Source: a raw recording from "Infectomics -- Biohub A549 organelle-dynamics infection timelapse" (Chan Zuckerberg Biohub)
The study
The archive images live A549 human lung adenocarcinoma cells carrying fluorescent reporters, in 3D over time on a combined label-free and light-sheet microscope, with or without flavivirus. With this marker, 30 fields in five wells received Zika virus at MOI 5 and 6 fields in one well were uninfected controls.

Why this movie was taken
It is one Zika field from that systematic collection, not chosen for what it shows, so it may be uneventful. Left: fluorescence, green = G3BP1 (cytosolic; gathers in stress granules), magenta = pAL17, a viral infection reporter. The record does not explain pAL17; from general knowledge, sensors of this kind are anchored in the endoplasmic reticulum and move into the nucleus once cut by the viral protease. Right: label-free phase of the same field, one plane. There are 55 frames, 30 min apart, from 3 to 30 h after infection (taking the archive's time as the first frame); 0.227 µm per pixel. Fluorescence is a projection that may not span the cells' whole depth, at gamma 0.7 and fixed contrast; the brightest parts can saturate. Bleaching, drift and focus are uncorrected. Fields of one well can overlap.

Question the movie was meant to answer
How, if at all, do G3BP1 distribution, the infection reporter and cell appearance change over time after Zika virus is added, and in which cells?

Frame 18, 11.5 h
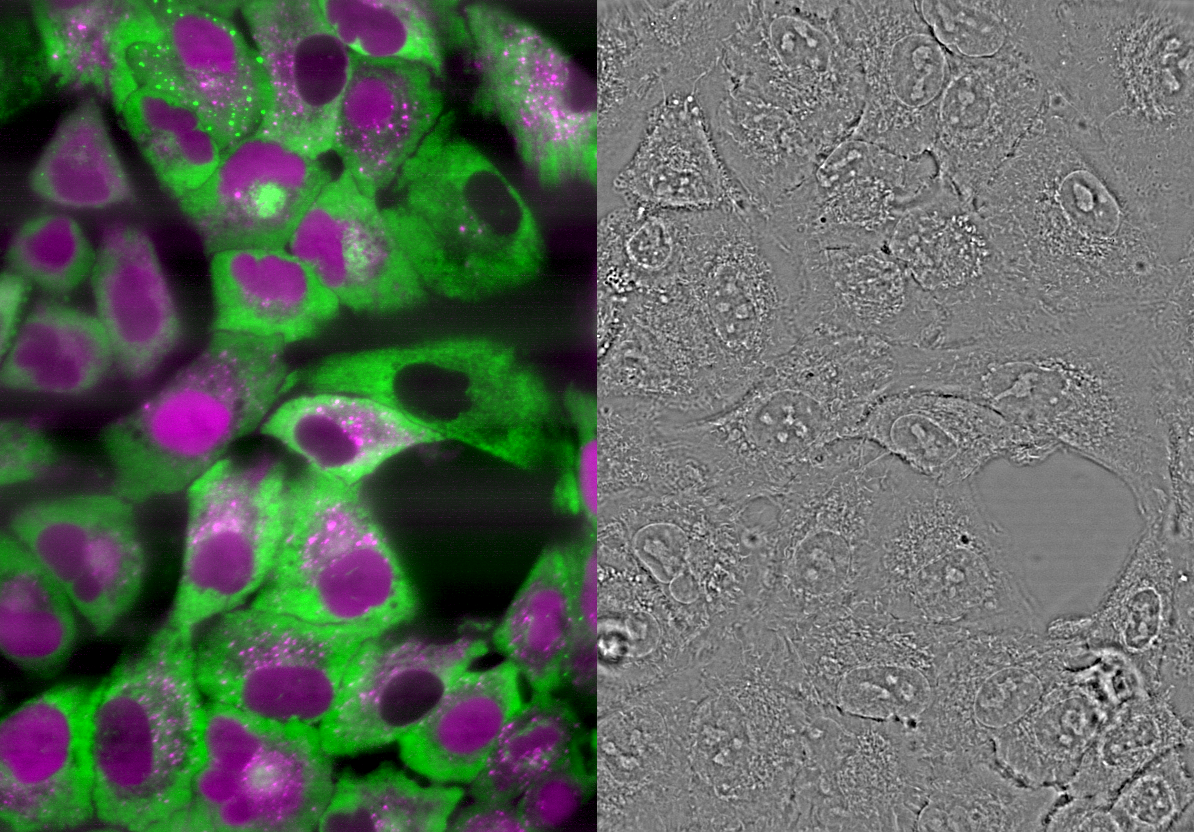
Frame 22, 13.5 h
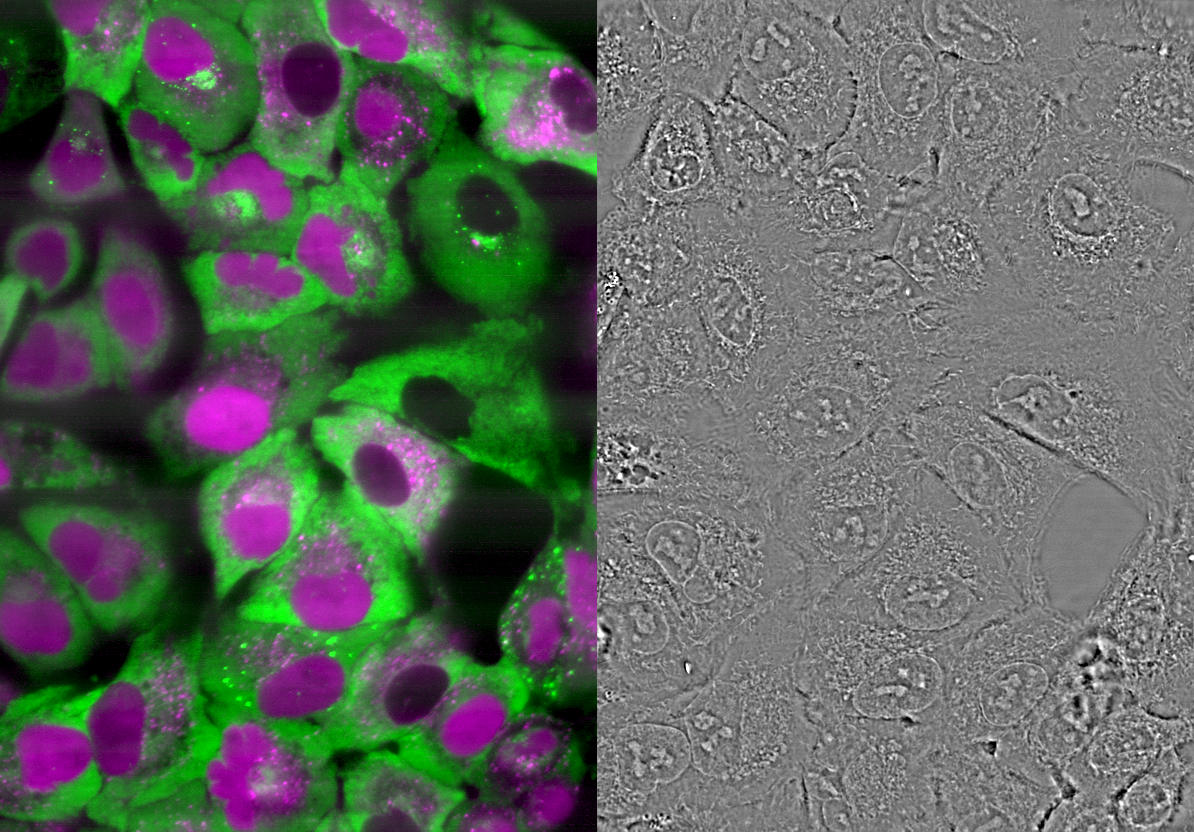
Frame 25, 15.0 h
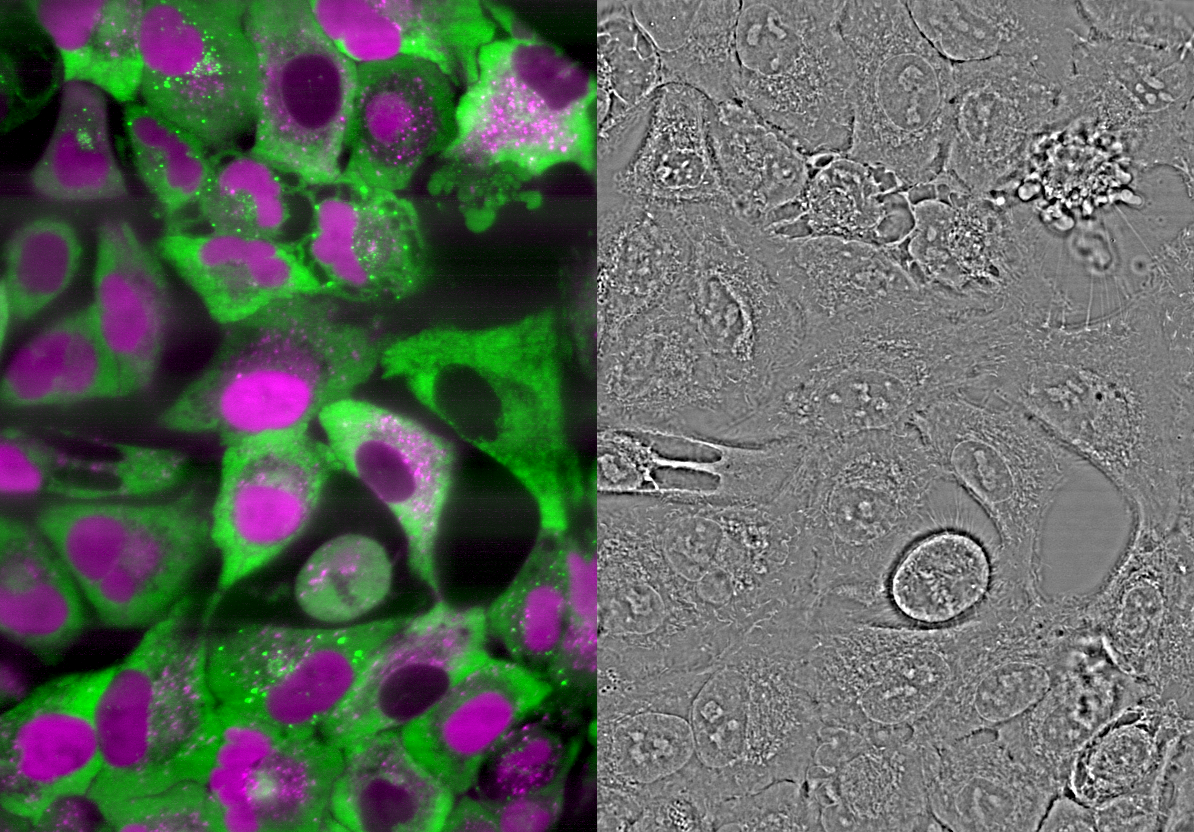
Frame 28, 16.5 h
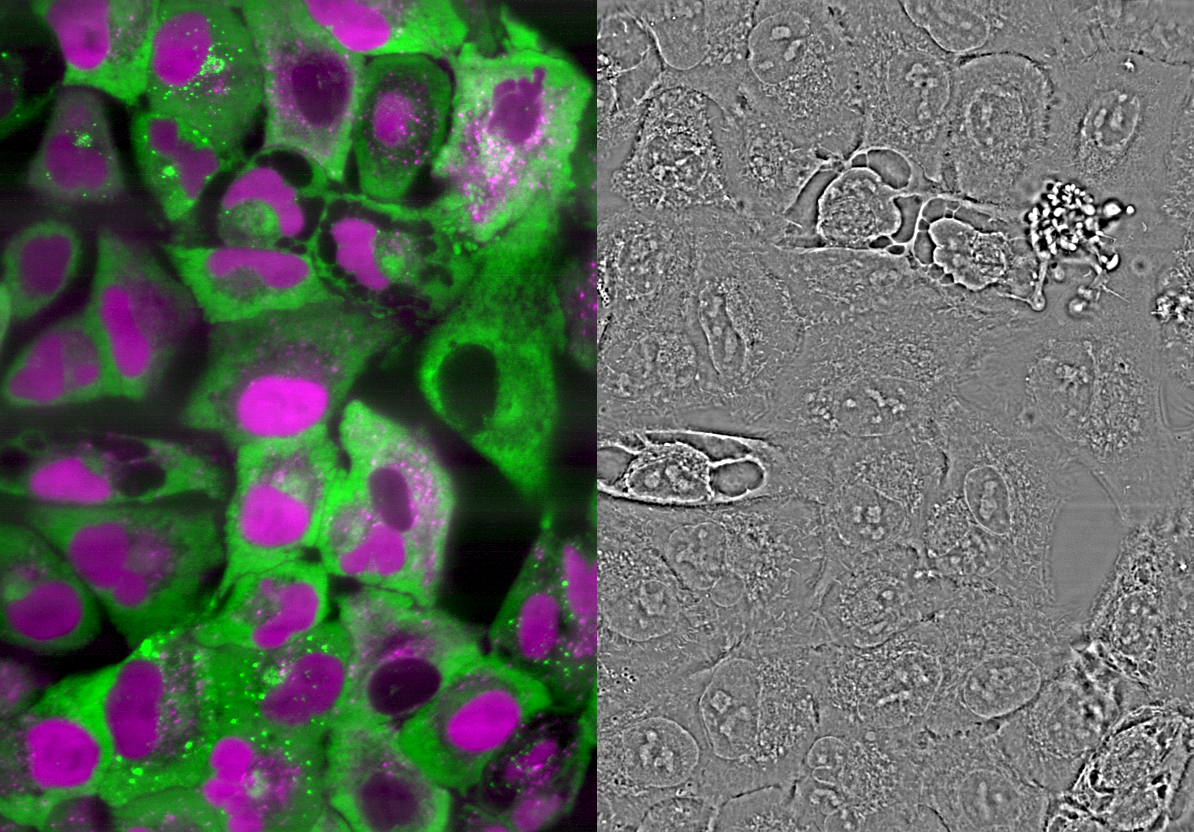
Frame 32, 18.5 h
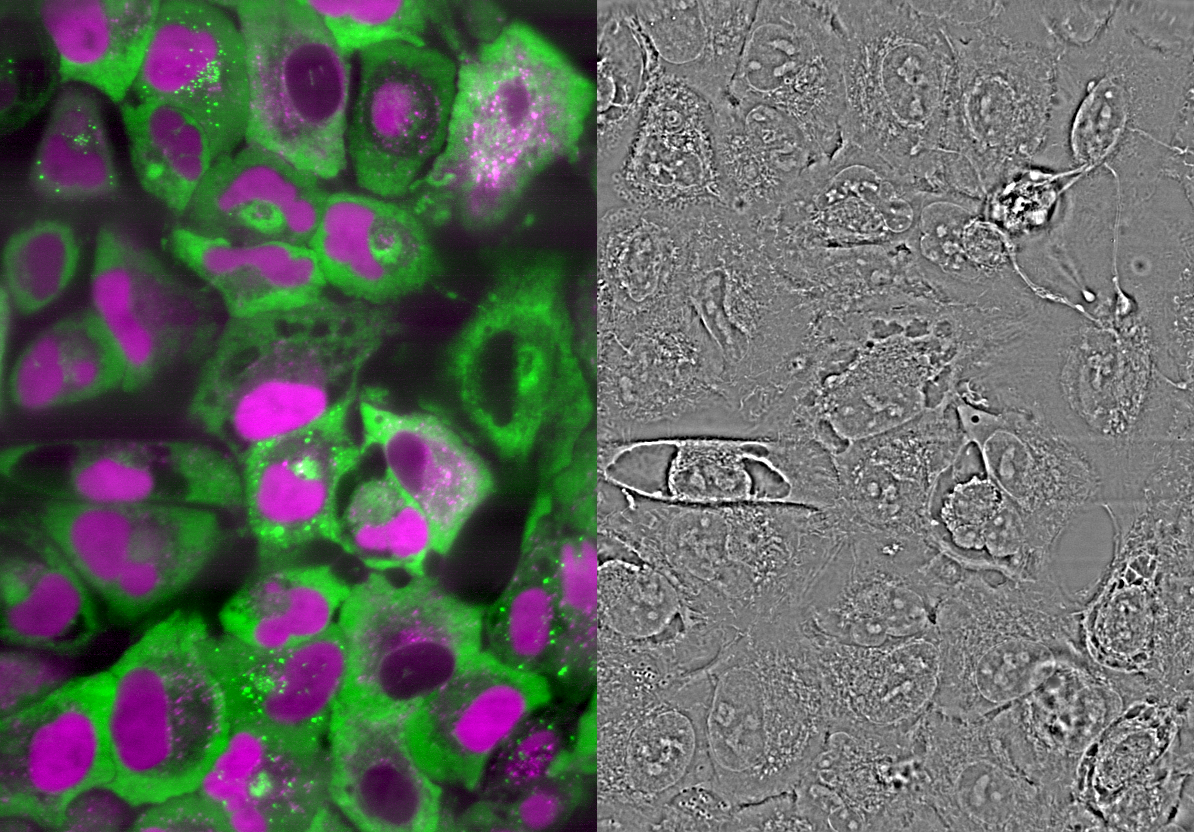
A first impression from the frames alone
Sisters build the same nuclear notch but with opposite G3BP1 content, and the sister with the G3BP1-poor notch survives. Seen: both daughters re-form pAL17-positive, indented nuclei by 11.5 h. In one, G3BP1 concentrates in the notch (11.5-14.5 h). That cell vacuolates, recovers a ring-like patch (17.5-20.0 h), turns granular at 20.5 h and is blebs by 23.0 h. In its sister the zone held by the curved nucleus looks paler in G3BP1 than the surrounding cytoplasm (clearest 16-24 h). It shows no obvious granules or giant vacuoles, shrinks with a spiky edge around 24.5-25 h while neighbours die, then spreads again and is alive at 30 h with a pAL17-positive nucleus. Established: Zika replication compartments can dent the nucleus. Inference: a notch mass may exist with or without G3BP1, so G3BP1 recruitment could be a separate step that predicts fate better than the notch does. Alternatively the pale zone is only Golgi or centrosome, and this sister carries little virus. One pair cannot establish this.

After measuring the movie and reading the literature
Zika-infected sister cells diverge; pale nuclear notch is ordinary
In both sister pairs followed from mothers already positive for the Zika reporter (2 of 2, one field), the sister that gathered more of the stress-granule protein G3BP1 beside its dented nucleus died and the other lived, but uninfected cells show the same pale dent, and pairs in other fields show that G3BP1 there does not reliably foretell death.

What was not tested comes first: the bays were not stained for viral RNA or organelles, sister pairs were not tracked blind, and sister fates in the uninfected well were not followed. The fate-predictor claim was checked on five pairs chosen by eye and came out mixed.

The observation itself holds. A cell with reporter in its nucleus and bright G3BP1 granules at 10.0 h divides, and its two daughters become visibly different. In the right daughter G3BP1 fills the bay of the curved nucleus (about 1.4-2.0 times cytoplasm at 12.5-15.5 h; the earliest of these rest partly on eye). It vacuolates, recovers, shows a G3BP1 ring, becomes granular at 20.5 h and is fragments by 23.0-23.5 h. In the left daughter the bay is pale (0.5-0.7, later about 0.4); no granules or giant vacuoles are seen, the cell contracts near 25 h, and it is alive at 30 h. But from 18.5 h the doomed sister's bay is also pale by median (0.6-0.8), and the survivor loses its notch after about 25.5 h.

The pale bay needs no virus. Uninfected A549 cells often have lobed nuclei cupping a pale, reporter-rich zone. An automated measure scores 29 of 55 uninfected notch measurements below 0.8, against about 33 of 100 reporter-positive ones. It is best read, by inference, as crowded ER, Golgi and centrosome. One of the first reader's own refutation conditions is therefore largely met.

What keeps some interest is the difference between sisters. In 2 of 2 pairs with a visibly reporter-positive mother, both in this field, one sister dies after notch G3BP1, giant vacuoles and granules, and the other shows none and lives to 30 h; in the second pair the survivor's nuclear reporter doubles to saturation. Even there the doomed bay had faded to 0.92-0.94 hours before death. Elsewhere the picture weakens. In B5 the G3BP1-rich sister is lost, but its survivor also vacuolates and later forms a patch. In D5 both form patches; the earlier one lives, the later and brighter one dies. In C5 both form patches and both live. So the first sister to gather G3BP1 is lost in 3 of 5 pairs, too few for a predictor. Nuclear reporter level does not sort fates either.

The projection may miss depth and could make a bay look paler, in infected and uninfected cells alike; it is unlikely to create a ring and puncta in one of two adjacent cells. G3BP1 at Zika replication complexes is known from fixed cells, and perinuclear replication compartments are known live. The record reports none of this, and I found no paper following infected sister pairs with G3BP1.

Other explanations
(a) G3BP1 recruitment is a distinct step on a shared viral compartment and predicts death (about 12%). The sister first to concentrate G3BP1 is the one lost in 3 of 5 pairs (two here, B5). D5: the earlier patch (0.99-1.6) is in the sister that lives, though the one that dies reaches the higher peak (2.34). C5: both build patches and vacuoles, the right one up to 2.63, and both live to 30 h. Also against: a C5 cell keeps a bright patch from about 15 to 30 h; in both main-movie pairs the dying sister's notch fades hours before death; the B5 survivor later vacuolates and builds a patch.
(b) The survivor carries cleaved reporter but little active virus (about 20% for the first pair, overlapping the main explanation). For: flat then falling nuclear pAL17, no vacuoles. Against: in the second pair the survivor's nuclear reporter doubles; in B5 the survivor's is equal or slightly higher (0.42-0.46 against 0.33-0.42). Reporter level therefore does not sort fates consistently.
(c) Projection or focus artefact (under 5% for the sister contrast). The projection may miss part of the depth, and cell thickness or nuclear overlap could make a bay paler or brighter. The same applies to uninfected cells, which is one more reason to call pale ordinary. It is unlikely to make a ring and puncta in one of two adjacent cells for hours. Nothing was averaged, all 55 frames were used; saturation limits the second pair's late reporter values.
(d) Chance or local effects where many neighbours die: not excluded with five pairs.

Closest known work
Nearest: PMC6613768 (opened, passages read): G3BP1 strongly colocalises with dsRNA and co-purifies with Zika replication complexes in fixed Huh7 cells. Same: G3BP1 gathering at likely replication sites. Differs: no time course, lineage, notch or fate in the passages read. What is left as new is only the different course of sisters, in a handful of pairs.
PMC10754076 (opened, passages read): live imaging of Zika ER main replication compartments beside the nucleus, compared with similar perinuclear regions in uninfected cells (both about 22% of cell area). Same: perinuclear mass, and the caution that controls have one. Differs: no G3BP1 or sisters in the passages read.
PMC10830107 (opened, passages read): G3BP1-dependent condensation of Zika RNA linked to disrupted replication organelles; G3BP1 excluded from SARS-CoV-2 replication organelles. Differs: no sister fates in the passages read.
PMC11647624 (opened, passages read): vimentin gathers at nuclear concavities in MDA-MB-231 cells and is needed for TGF-beta-induced nuclear dysmorphia in A549, without virus. An ordinary possible cause for notches.
PMC13517270 (opened, searched for nuclear-shape and G3BP1 words, no match; abstract): NS3-driven juxtanuclear compartment.
PMC9640912 (not opened, abstract): protease-released live dengue reporter at single-cell resolution.

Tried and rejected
'Patch means death': rejected as a rule by C5 (both live) and weakened by D5.
A check: swapped seeds, jumped between cells; discarded.
A check survey: misses many cells, repeats cells across frames and sometimes places the zone over a neighbour or gap. By it, pale notches are if anything less frequent in reporter-positive cells (about 33 of 100) than in uninfected ones (29 of 55), partly because some bays there hold G3BP1: 95th percentile above 1.8 in about 40 of 100 against about 10 of 55. It also scores 11 of 55 uninfected measurements above 1.2 (about 23 of 100 reporter-positive), so a high median is not specific. Ten uninfected measurements passed the reporter-positive cut (5 of them below 0.8), so that cut is not clean. On known cells it gave: right sister 1.70, 1.54, 0.98, 0.74, 0.57 (frames 20, 24, 32, 36, 40); patch-bearing neighbour 1.45, 1.01, 1.51, 1.62, 2.00 (frames 20, 24, 32, 36, 40), so it missed that patch once; left sister 0.96, 0.65, 0.59, 0.55, 0.37.
A check: hand-placed circles with a reference that can include neighbours; pairs chosen by eye, not blind or exhaustive. The mothers in B5, C5 and D5 were not clearly reporter-positive before division, and D5 nuclear reporter stays low (0.06-0.17), so these are weaker matches. The B5 loss (shrunken nucleus at frame 41, fragment at 42, gone at 43) is read as death; moving out of view is not excluded.
Searches for discordant infected sisters and live G3BP1 fate in flavivirus infection found nothing matching.

